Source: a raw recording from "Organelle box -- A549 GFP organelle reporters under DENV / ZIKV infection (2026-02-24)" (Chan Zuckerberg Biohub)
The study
Live A549 human lung adenocarcinoma cells, each well carrying one GFP-tagged organelle marker (MAP4, TOMM70, VPS35, ATG101, RAB11A or PEX3), were imaged in 3D under dengue virus infection, Zika virus infection or no infection (two uninfected wells). The collection pairs organelle reporters with label-free phase; nobody chose this field for what it shows.

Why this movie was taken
It is one of nine PEX3 fields from the Zika well, D6. Left panel: GFP-tagged PEX3, a peroxisome marker, as the archive's maximum projection, which may not span the whole cell depth; gamma 0.7, fixed contrast, and the brightest parts can saturate. Right panel: the same field in label-free phase, one plane, reconstructed from brightfield. Scale 0.352 µm per pixel. There are only 4 frames, at 0, 6, 12 and 18 h after the first frame; filming began a few hours after virus was added, and the exact delay and the dose are not given. No channel reports which cells are infected. Cells can move, divide or detach unseen between frames. Bleaching, drift and focus are not corrected. Fields of one well may overlap and are not independent replicates.

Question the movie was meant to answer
Do the distribution and brightness of the peroxisome marker, and the form and number of cells, change over 18 h in a Zika-exposed well, and how does this compare with uninfected and dengue wells?

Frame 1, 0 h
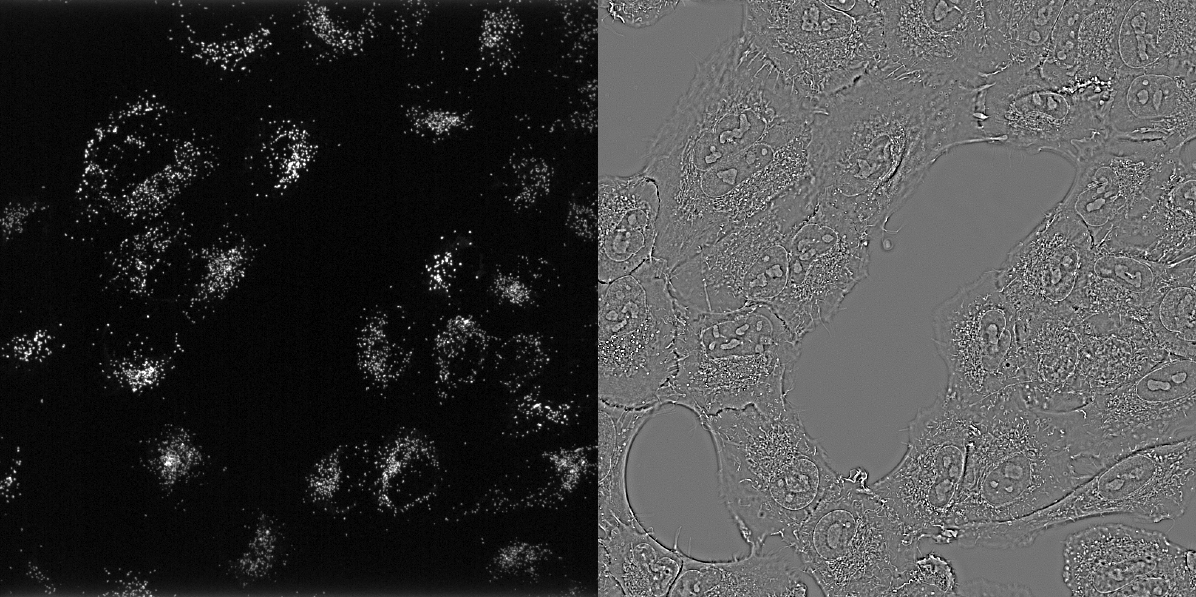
These A549 cells are lung epithelial cells whose peroxisomes carry GFP-tagged PEX3, a membrane protein that docks the chaperone PEX19 and so helps insert other peroxisomal membrane proteins. Peroxisomes break down very long fatty acids, start ether-lipid synthesis, handle hydrogen peroxide and host some MAVS, an antiviral signalling adaptor. In mammalian cells they are spaced largely by microtubules and contacts with the ER, the membrane on which Zika replicates. In other studies, flavivirus capsid proteins bound PEX19, and Zika-infected fetal astrocytes lost 60–70% of their peroxisomes by 48 h (PMC6678468), so the movie asks whether peroxisome number, position or brightness shifts here.

For now the peroxisome population looks plentiful and ordinary. Most cells hold many separate puncta, densest beside or around the nucleus and sparser toward the edge, and a few already pack them into a tight group on one side of the nucleus. Nearly all PEX3 is on organelles, but a cell near the central gap also shows a faint diffuse arc beside its nucleus, so some marker may lie off peroxisomes. Neighbours differ in density and brightness, probably through expression, cell shape and depth. The cells are spread and joined into a sheet around several open gaps, the central one about 5,200 µm², with intact nuclei, clear nucleoli and granular cytoplasm; at the sheet's edge two nuclei lie side by side, in one binucleate cell or two overlapping cells. Few, if any, look rounded or dying. Virus was already present for hours, so this is an early reference, not an uninfected baseline, and no individual cell can be called infected.

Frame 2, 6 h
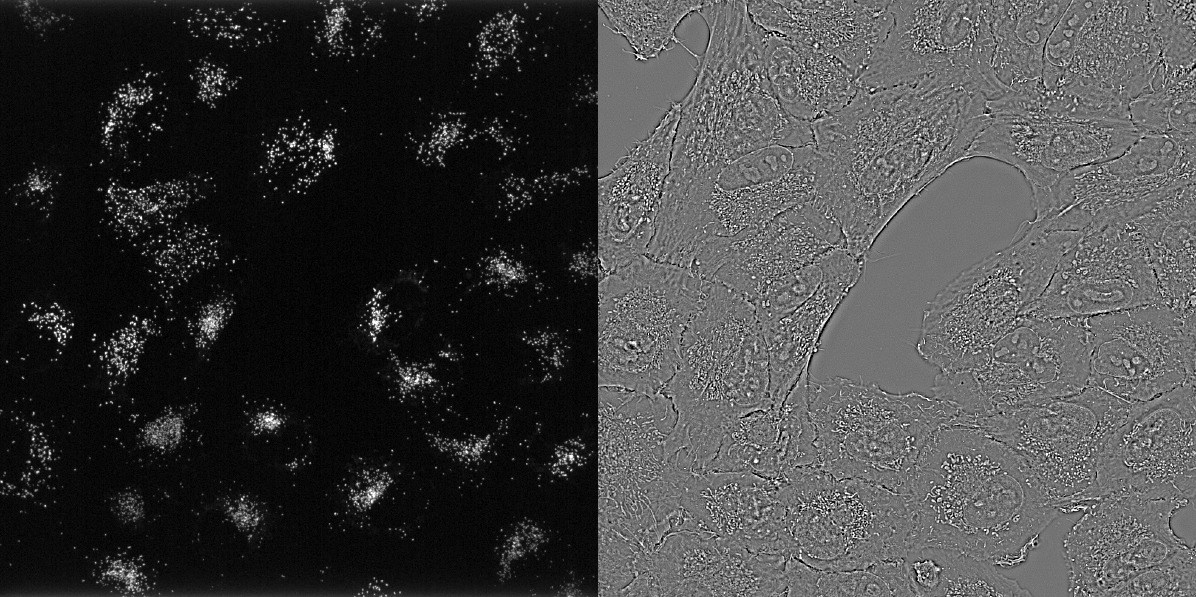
The sheet has been closing its open spaces by crawling and spreading. Cells have filled the lower-left gap, roughly halved the upper-left one as neighbours moved into it, and narrowed the central gap from about 5,200 to 2,850 µm². Around the central gap, cells on one side push out broad, thin margins, probably actin-driven lamellipodia. The opposite border is smooth and concave, as expected of an edge under actomyosin tension; other epithelia likewise crawl at convex edges and contract along concave ones (PMC12527913). I see no clear division or widespread rounding, so any infection has not visibly stopped movement or adhesion.

Peroxisomes remain abundant and punctate. Somewhat more cells hold them in a tight group beside the nucleus, while others still scatter them widely, but the densest groups are no brighter than those at 0 h and the typical spacing between peroxisomes has hardly changed. Microtubule rearrangement during migration, cell thickness or virus-driven ER remodelling could all shift individual cells; this field cannot separate them. The faint PEX3 haze again lies around the nucleus of a gap-edge cell, probably the same one now moved into the gap, and is no stronger than at 0 h.

The two nuclei that lay together at the sheet's edge have moved apart, each with its own peroxisome group, so they probably belong to two cells.

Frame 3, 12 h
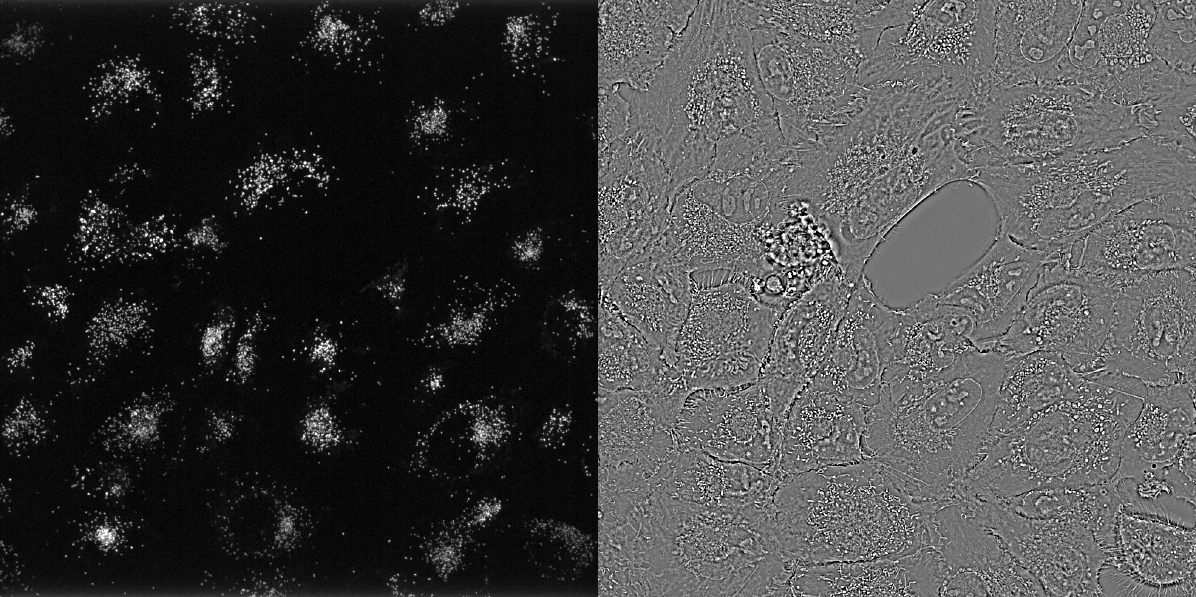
The sheet has nearly sealed itself: the upper-left opening is essentially covered and the central gap has shrunk to a small oval of about 1,170 µm², well under half its 6 h size. Almost its whole rim is now smooth, including the side that earlier pushed out broad margins, so late closure probably relies more on actomyosin tension around the edge, as in other closing epithelia (PMC4510701).

Beside the gap, a compact, blebbed, highly refractile mass has appeared on the sheet. It is probably a dying, extruded cell; a PEX3 cluster coincides with part of it, though that could belong to a cell beneath, and debris settling from elsewhere is possible. Virus-induced death could explain it, but so could ordinary turnover or crowding. Fine spikes fringe several cell borders, densest around a cell at the sheet's lower edge that appears to be pulling in, and are probably retraction fibres or filopodia.

Peroxisomes remain abundant and punctate, with no field-wide loss. One cell packs them into a knot denser than any seen before. Two slender cells with PEX3 clusters now lie side by side where one cluster stood out before, through an unseen division or a neighbour moving in. Faint PEX3 haze marks a narrow gap-edge cell and a few others, perhaps mislocalised marker, but thickness or expression could also explain it.

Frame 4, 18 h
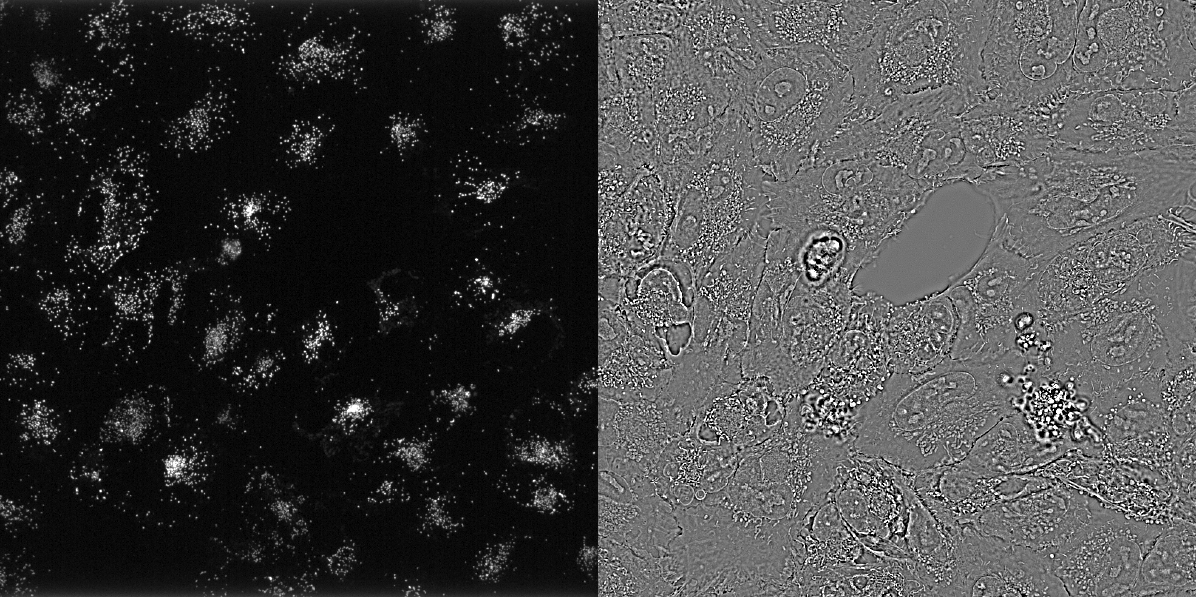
Some cells are now deteriorating while closure of the sheet has stalled: the central gap is about 1,130 µm², almost unchanged since 12 h. Part of its rim has turned from smooth to ragged, with thin, uneven margins on the side nearest the refractile body, so tension there has probably slackened or cells are crawling again. The blebbed mass has given way to a compact, refractile rounded body with blurred PEX3 signal, which makes a dying cell likelier than settled debris. New granular, refractile clusters lie on or among cells below and to the right of the gap, and several cells have coarse, dark-edged contours or vacuole-like spaces. Three uninfected fields at the same time show no refractile clusters this strong, which fits Zika injury, but this is one field; in other work low-dose Zika did not kill wild-type A549 cells over six days (PMC7349056), so crowding or imaging stress could contribute.

Peroxisomes persist as puncta even near the damaged cells, with no field-wide loss. Two cells pack them into very bright knots beside the nucleus, perhaps by gathering along microtubules or through cell contraction. The PEX3 haze is no brighter in the gap-edge cell, but it now forms a lacy mesh around the nucleus of two other cells, one of which holds a bright knot. It may be marker on mitochondria or ER: in HeLa cells, higher expression puts PEX3-GFP on mitochondria without virus (PMC4172262).

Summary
These A549 cells form a migrating epithelial sheet, and GFP-PEX3 marks peroxisomes, which handle fatty acids, peroxide and some antiviral signalling. Microtubules and ER contacts probably set where they sit. At 0 h the cells were spread around several open gaps, with intact nuclei and many separate peroxisomes. By 6 h they had closed much of this space, narrowing the central gap from about 5,200 to 2,850 µm², with broad, probably actin-driven margins on one side and a smooth, probably tensed edge opposite. By 12 h only a small, mostly smooth-rimmed central gap of about 1,170 µm² remained, and a blebbed mass had appeared beside it. Between 12 and 18 h closure stalled and part of the rim turned ragged; by 18 h more refractile, granular clusters and coarse, vacuole-like cells had appeared, probably dying or stressed. Peroxisomes stayed abundant and punctate throughout. Some cells grouped them tightly beside the nucleus from the start, and unusually dense knots appeared in one cell at 12 h and two at 18 h. Faint PEX3 haze was present in a gap-edge cell from 0 h and in a few cells later.

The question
The movie and a few comparison fields answer this partly. Detected puncta rise by about a quarter over 18 h (roughly 1,950 to 2,420), against 35–60% in three uninfected fields, about 25% in one dengue field and no change in a second Zika field. Mean PEX3 signal in the field rises about 27%, within the uninfected range (17–42%), while the second Zika field falls about 8%. PEX3 clusters, a rough guide to cell number, rise from about 25 to 38, also within the uninfected range, though entry and unseen division cannot be separated. The typical spacing of peroxisomes does not change, and a comparably dense knot occurs in an uninfected field, so no Zika-specific loss or clustering is shown. Cell form differs more clearly: strong refractile clusters, absent from the three uninfected fields, cover about 570 µm² here at 18 h, but only about 20 µm² in the second Zika field, which also has some vacuolated cells, and were not detected in the dengue field at 18 h. Infection was not marked, each treatment rests on one or two wells and gaps differed at the start, so a Zika effect on cell form is plausible but not established.

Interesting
1. The gap-edge cell with PEX3 haze seems to hold relatively few peroxisomes at 12 and 18 h, and at 18 h two other hazy cells have lacy signal around the nucleus. The mesh in one resembles mitochondria in phase. Since haze is already present at 0 h, high expression may suffice (PMC4172262), or peroxisomes may be scarce. Low confidence: cell identity across frames is uncertain. Test with PMP70, ER, mitochondrial and viral-envelope staining.

2. Individual puncta keep or slightly gain brightness in both Zika fields over 18 h, while their median falls about 2–15% in the uninfected and dengue fields. Larger peroxisomes, more PEX3 on each, or flatter, less crowded cells could explain it. Low confidence: one well, small difference, focus uncorrected. Test with more wells matched for density, and peroxisome size at higher resolution.

3. The gap stalls at 18 h with part of its rim ragged, near dying cells, whereas gaps in the three uninfected fields closed or kept shrinking. Weak tension, lost traction or poor local adhesion could hold it open. Moderate confidence in the stall, low in its cause, since gaps in the second Zika field still shrank. Test by imaging actin and myosin, with laser cuts of the rim, in infected and uninfected wells.

